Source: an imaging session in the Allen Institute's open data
# One photograph pushes the inhibitory cells of visual cortex towards their blank-screen state

A mouse learning a visual task watched eight photographs for an hour. Most inhibitory neurons in its primary visual cortex answered each flash with a brief pulse. One photograph did something more. As it repeated, the calcium signal of about two-fifths of the cells climbed over six seconds to a high, steady level, while that of a smaller group fell almost to baseline. The resulting pattern resembled the one the same cells adopted in two short periods when no picture was being shown at all.

One guess is that this photograph releases a group of mostly upper-layer inhibitory cells that the other seven hold down. The population also signalled picture changes that the mouse never acted on, and it responded strongly to very small movements of the body. All measurements below come from one session in one mouse.

## The circuit and the experiment

Cortical inhibitory neurons, or interneurons, come in several classes. As other work has established, parvalbumin (PV) cells inhibit the cell bodies of excitatory neurons, and somatostatin (SST) cells inhibit their dendrites. Cells containing vasoactive intestinal peptide (VIP) are concentrated in the upper layers and mainly inhibit SST cells, which inhibit them in return. Layer 1 has further types of its own. Here all classes carried the calcium indicator jGCaMP8s, so they were recorded together but cannot be told apart.

A two-photon microscope followed 277 interneurons about 11 times a second, in eight planes through a column 400 µm wide. Of these, 31 lay in layer 1, at a depth of 32 µm. Another 150 lay at 94–188 µm, roughly upper layer 2/3, and are called the upper cells here. The 96 deep cells lay at 238–308 µm, in lower layer 2/3 and perhaps the top of layer 4. Activity is given as ΔF/F, the percentage by which a cell's fluorescence exceeds its baseline.

The mouse, a four-month-old male, stood on a wheel with its head fixed. A picture flashed for a quarter of a second every 0.75 s, with grey in between. After a variable number of repeats it changed, and a prompt lick earned water. Licking too early postponed the change. This is the first training stage to use photographs rather than gratings. The pictures are named here by their catalogue numbers.

The mouse worked intermittently, catching 74 of 231 changes with a median reaction time of 0.55 s. In its two attentive stretches it caught 64% of changes and also licked at 17% of repeated flashes. In the last 16 minutes it caught only 4 of 80.

## Picture 62 divides the population

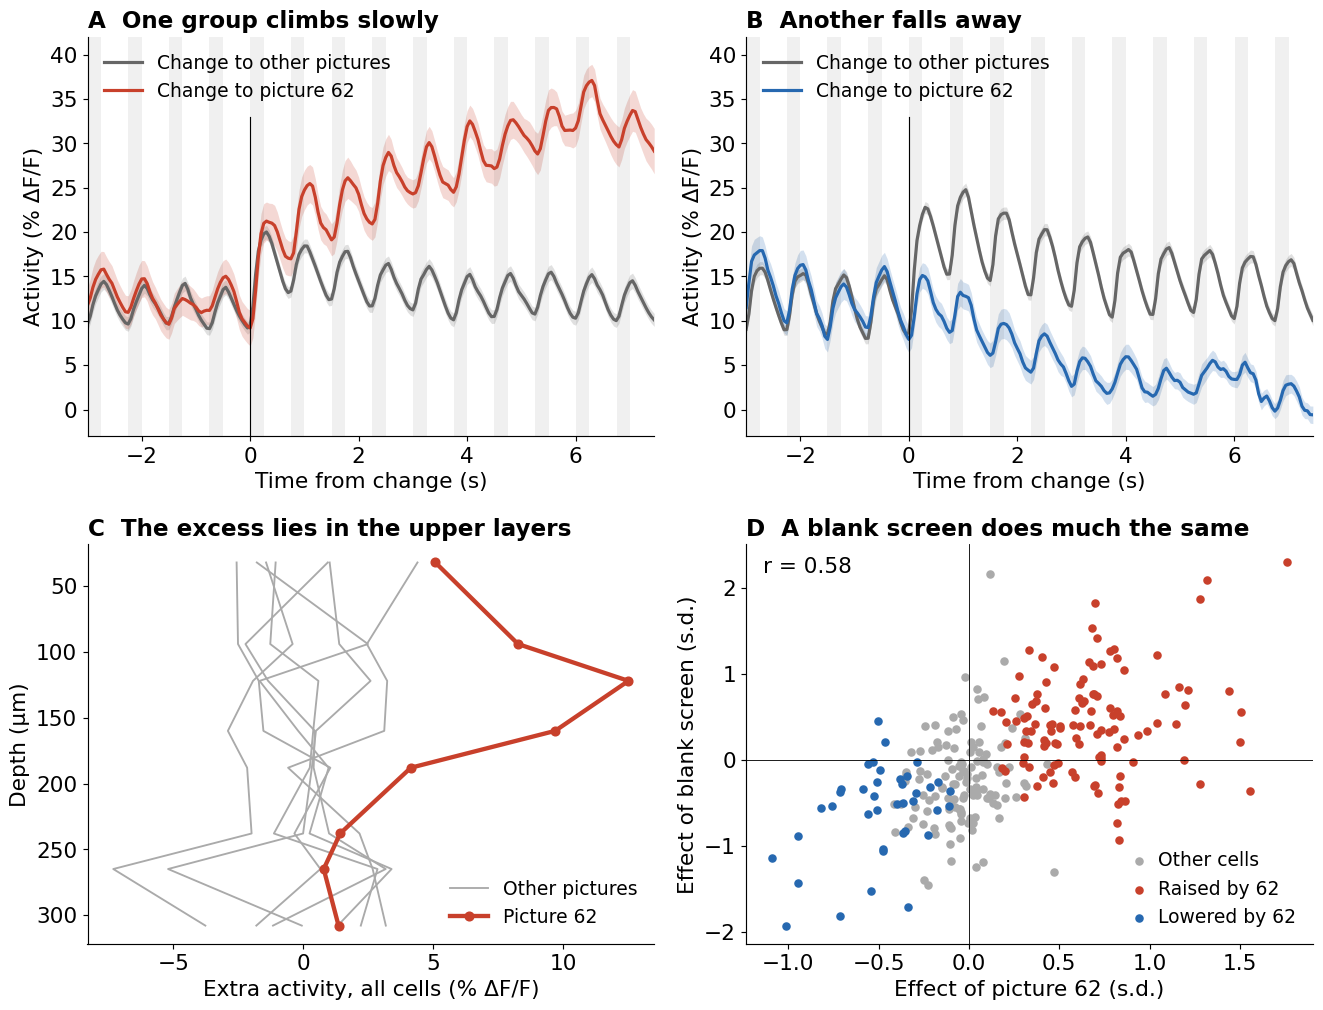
Picture 62 raised the sustained activity of 114 cells (41%) above their level during the other pictures, and lowered it in 39 (14%). No other picture raised more than 47 cells, and shuffled picture labels yielded at most two. Only the raising was exceptional, since each of the other pictures lowered some 20 to 70 cells. Measured on presentations that played no part in choosing the cells, the raised group sat at 31% ΔF/F, against 12% during other pictures. The lowered group sat at 2%, against 13% (panels A and B, where grey stripes mark flashes).

The raised cells showed little preference for this picture when it first appeared. Its first flash lifted them by 9% ΔF/F, as the other seven did (8–10%). The difference accumulated afterwards, reaching half its final size by the fourth flash and levelling off after about six seconds. It was undiminished beyond 30 repeats, and two-thirds of it vanished within about two seconds of the next change. Even at the plateau the pulse added by each flash was ordinary. What had risen was the level between flashes. The lowered cells diverged sooner, with a weak response to the very first flash.

Much of the climb is probably calcium accumulating in cells that keep firing. Estimated with allowance for the signal's slow decay, the raised cells' firing stayed near its first-flash level as picture 62 repeated. During the other pictures it fell by about 40% within four flashes. What marks picture 62, on this estimate, is that the cells fail to quieten.

The net excess depended strongly on depth (panel C). It averaged 9% ΔF/F across all upper cells, peaked at 12.5% in the plane at 122 µm, and was only 1% across deep cells. Half of the upper cells were raised, against a third of the deep ones.

Movement does not explain this. The mouse licked equally often during picture 62 and moved slightly less. When it was still and not licking, upper cells averaged 20% ΔF/F during this picture and 8% during the others. The pattern across cells recurred in both halves of the hour (correlation 0.80). It also survived full subtraction of the glow from surrounding axons and dendrites.

## A similar pattern appears without a picture

The recording included about 18 s of blank screen, presumably grey, before the task and 17 s after it. Cells raised by picture 62 tended to be more active on the blank screen than during the other pictures (86 of 114). Cells lowered by it were nearly all less active (37 of 39). Across the population, the effects of the blank screen and of picture 62 correlated at 0.58 (panel D). For the other seven pictures the correlation lay between −0.28 and 0.07.

A classifier trained to name the picture from the cells' activity, and forced to choose one of the eight, called 44 of 47 blank moments picture 62. It never made that mistake with another picture in the adjoining five minutes. The evidence is brief, however, and the resemblance was weaker in the opening blank (0.39) than in the closing one (0.59). The raised group stood about 20% ΔF/F above its usual level in the closing blank. In the opening one it showed an excess, about half as large, only after allowing for how little the mouse moved.

Other work suggests a mechanism. VIP cells favour low contrast and are suppressed by high contrast, whereas SST cells do the opposite (Millman and colleagues, eLife, 2020). My guess is that picture 62 offers little contrast in the part of the visual field that this column sees. SST-like cells would then lose their drive, and VIP-like cells would escape their inhibition. The immediate weakness of one group, the persistence of the other and the depth of the excess fit this idea. Yet the picture was not invisible to the column, because its flashes still evoked pulses. The raised group is also probably too large to consist of VIP cells alone.

There are alternatives. VIP and PV cells can gradually increase their responses to a sustained stimulus (Heintz and colleagues, Nature Communications, 2022), which could offset the usual decline. Neither the pictures nor the cells' identities were available to settle this. If the guess is right, picture 62 is special only for this patch of cortex, and a patch looking elsewhere might single out another.

## Nearly all cells follow the flashes, and a change more than doubles the response

Repeated flashes excited 247 cells (89%) and suppressed 15 (5%). The population began to rise about 50 ms after picture onset and peaked at about 0.3 s. Three pictures produced later peaks, at 0.39–0.44 s, which suggests an added response to their disappearance. Most cells (88%) distinguished among the pictures, and together they identified the picture on 96% of flashes withheld from the classifier's training. The average pulse shrank from 4.8% to 2.6% ΔF/F between the first and last quarters of the hour, whether through habituation, waning arousal or bleaching.

Few cells peaked at the end of the grey interval, as a cell anticipating the next flash would. There were four, or 18 once the surrounding glow was fully subtracted. That is notable because in well-trained mice many VIP cells ramp up between familiar pictures and are suppressed by each flash, whereas novel pictures excite them (Garrett and colleagues, eLife, 2020). This mixed population looks more like the novel case. That would suit an early stage of learning, although it is unknown how many days the mouse had already spent with these pictures.

A new picture evoked an average rise of 9.1% ΔF/F, against 3.8% for later repeats of the same picture. The enhancement was reliable in 254 cells (92%), and was as large in proportion when the mouse neither moved nor licked. First responses were similar for all eight pictures (7–10%), but responses to repeats differed threefold (1.7–5.4%). The simplest mechanism is adaptation of the excitatory inputs that a repeated picture keeps using, with a new picture recruiting rested ones. No explicit prediction is needed.

## The cells report changes that the mouse ignores

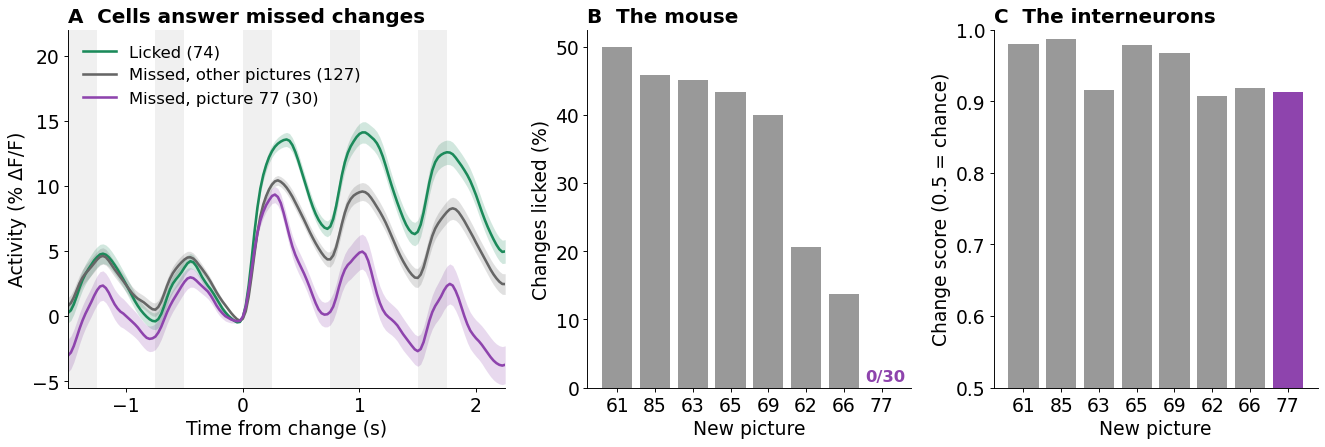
The mouse never licked in time for a change to picture 77, in 30 opportunities (panel B). Nine of these fell in its attentive stretches, when it caught 71% of changes to other pictures. Yet the interneurons answered picture 77 with a rise of 8.0% ΔF/F, close to their usual response (panel A), and identified it on 26 of the 30 occasions. On a score for telling changes from repeats, where 0.5 is chance and 1 is perfect, they reached 0.91 (panel C). Their score for picture 63, which the mouse caught 14 times in 31, was 0.92.

The change signal also outlasted the animal's interest. In the final 16 minutes, when the mouse caught 5% of changes, the cells still scored 0.94, against 0.97 in the attentive stretches.

Cortex and behaviour may not have been wholly unrelated. The three pictures the mouse caught least often all had lower scores, and score and success correlated at about 0.7, a borderline result with only eight pictures. This fell to about 0.4 when only missed changes were scored. Caught changes also evoked larger responses than missed ones, 11.0% against 8.3% ΔF/F. After allowing for picture, time and prior movement, that gap was 1.6 ± 0.6% (standard error). Repeated flashes followed by a mistaken lick showed a similar excess, 2.0 ± 0.2%, so the gap may reflect the action getting under way rather than better seeing.

Missed changes drove these cells harder (8.3%) than the repeats that drew a lick (5.2%). The decision cannot be a simple threshold on their summed response. Probably the limit lies in how later circuits use the signal. The mouse also licked less during repeats of picture 77 (10% of flashes against 18% when attentive), so it may have been responding partly to particular pictures rather than to change as such.

## Fidgeting recruits most of the cells that running does

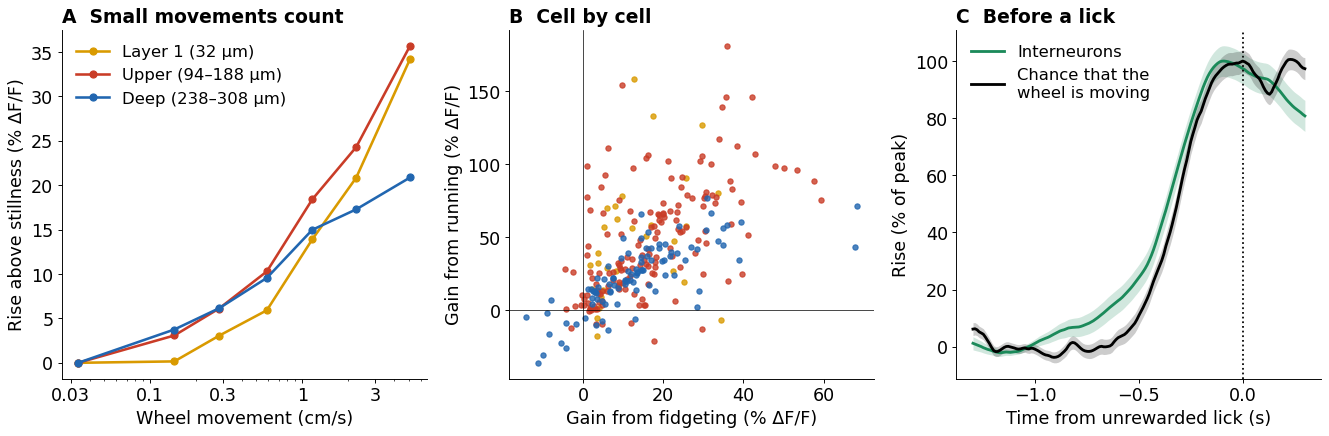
This mouse hardly ran. It managed about 23 s of forward running, in two bouts within a single minute, averaging 7 cm/s. It was still for 32% of the hour and spent 38% fidgeting, rocking the wheel at around 1 cm/s with little net travel.

Those small movements mattered (panel A). With licking excluded and picture and time allowed for, fidgeting raised 241 cells (87%) and lowered nine. The median cell gained 13% ΔF/F. The pulse evoked by each repeated flash also doubled, from 2.3% to 4.6%.

Running raised 209 cells reliably and lowered few. The median gain was 31% ΔF/F, but cells differed widely, with the middle half gaining between 14% and 59%. These differences recurred across the two bouts (correlation 0.85), and cells that gained most from fidgeting tended to gain most from running (rank correlation 0.65; panel B). Deep and upper cells responded alike to the smallest movements, but at about 5 cm/s the deep cells had gained 21% and the upper cells 36%. Layer 1 cells were the least sensitive to small movements, yet matched the upper cells at that speed.

Such broad recruitment agrees with the finding that locomotion excites VIP, SST and PV cells alike during visual stimulation (Pakan and colleagues, eLife, 2016). Here it needed no locomotion. A common arousal signal, perhaps carried by acetylcholine, is a plausible source. Displacement of the tissue is an unlikely one, because it should dim many cells as well as brighten others.

Movement and picture 62 were largely separate influences. A cell's gain from the picture said little about its gain from fidgeting or running, with rank correlations of about 0.2 or less in either direction. Picture 62 therefore does not simply reproduce the aroused state.

## Interneurons rise as the body stirs before a lick

The mouse began 310 unrewarded bouts of licking well away from any change or reward. Before these, the population rose by about 6% ΔF/F beyond its usual response to the flashes (panel C above). The rise was half complete 0.36 s before the tongue reached the spout, and 226 cells (82%) were elevated 0.1–0.3 s before contact.

The body was already stirring by then. The chance that the wheel was moving followed almost the same course, only about 0.05 s behind the cells, which is less than the interval between images. When the mouse started from stillness, the cells began to rise roughly 0.1 s before the first detectable movement and were halfway up as it began.

The rise was similar for licks that came at the usual delay after a flash and for licks that did not. It is therefore unlikely to be just an unusually strong visual response that provoked the lick. Nor was it specific to licking. A rise of about 7% accompanied 75 twitches of the wheel without any lick, with a similar pattern across cells (correlation 0.70), and it too roughly coincided with the movement.

These interneurons probably receive a general signal that the animal is starting to move. The timing cannot separate a copy of the motor command from a burst of arousal, and unmeasured movements of the face or eyes could come earlier still.

## Depth matters more than sideways distance

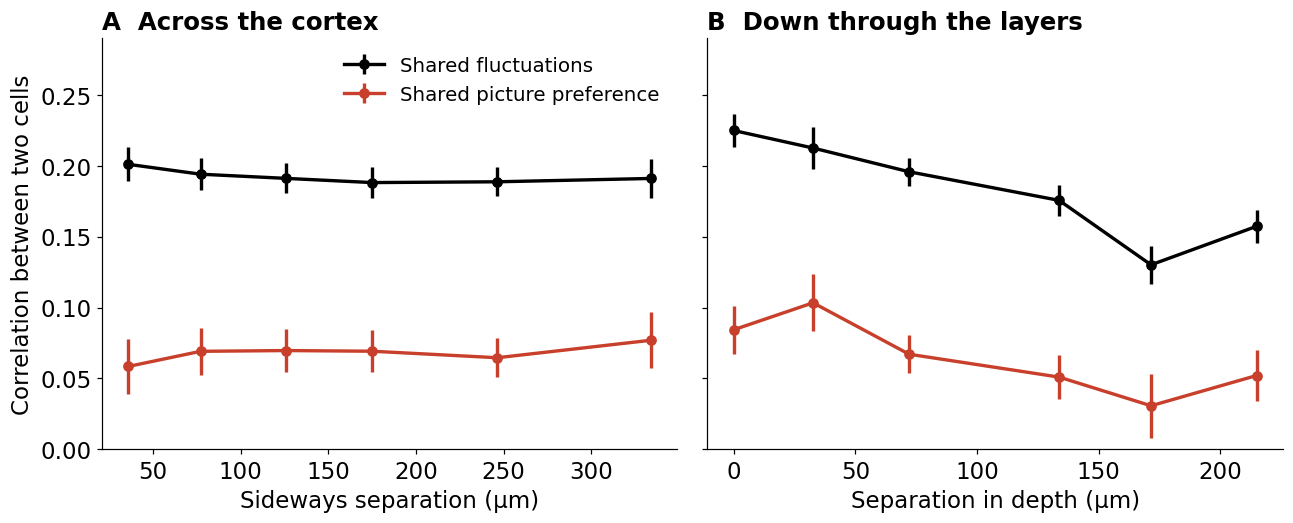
Once the average effects of pictures, wheel movement and licking were set aside, pairs of cells still fluctuated together, with a mean correlation of 0.19. Sideways distance made almost no difference (panel A). Cells 15–50 µm apart correlated at 0.20 and cells more than 300 µm apart at 0.19. Pairs within a single plane showed a modest local excess, 0.26 against 0.22, which shared background light could contribute to. Similarity of picture preference, judged by sustained activity, was weak at every distance (0.06–0.08). The brief pulses were more alike in their preferences (about 0.35), again with little regard to distance.

Separation in depth had a clearer effect (panel B). The correlation was 0.23 within a plane, 0.21 between planes less than 50 µm apart, and 0.15 across 150 µm or more. The decline remained without layer 1 and after full subtraction of background glow, which lowered the overall mean to 0.13.

Upper and deep cells also differed in tempo. An upper cell's activity typically took 3.3 s to lose half its resemblance to itself, whereas a deep cell's took 1.1 s. Upper cell bodies were smaller too, about 12.5 µm across against 15 µm. The slowness could reflect calcium handling as well as firing.

A changing mixture of cell classes would account for these differences, with more small VIP-like cells above and more large PV-like or SST-like cells below, all sharing inputs that span the column. That remains a guess until the cells are identified, and among upper cells those raised by picture 62 were no smaller than the rest. It makes a definite prediction: the upper cells that stay active during picture 62 should prove rich in VIP cells, and those that fall away rich in SST cells.

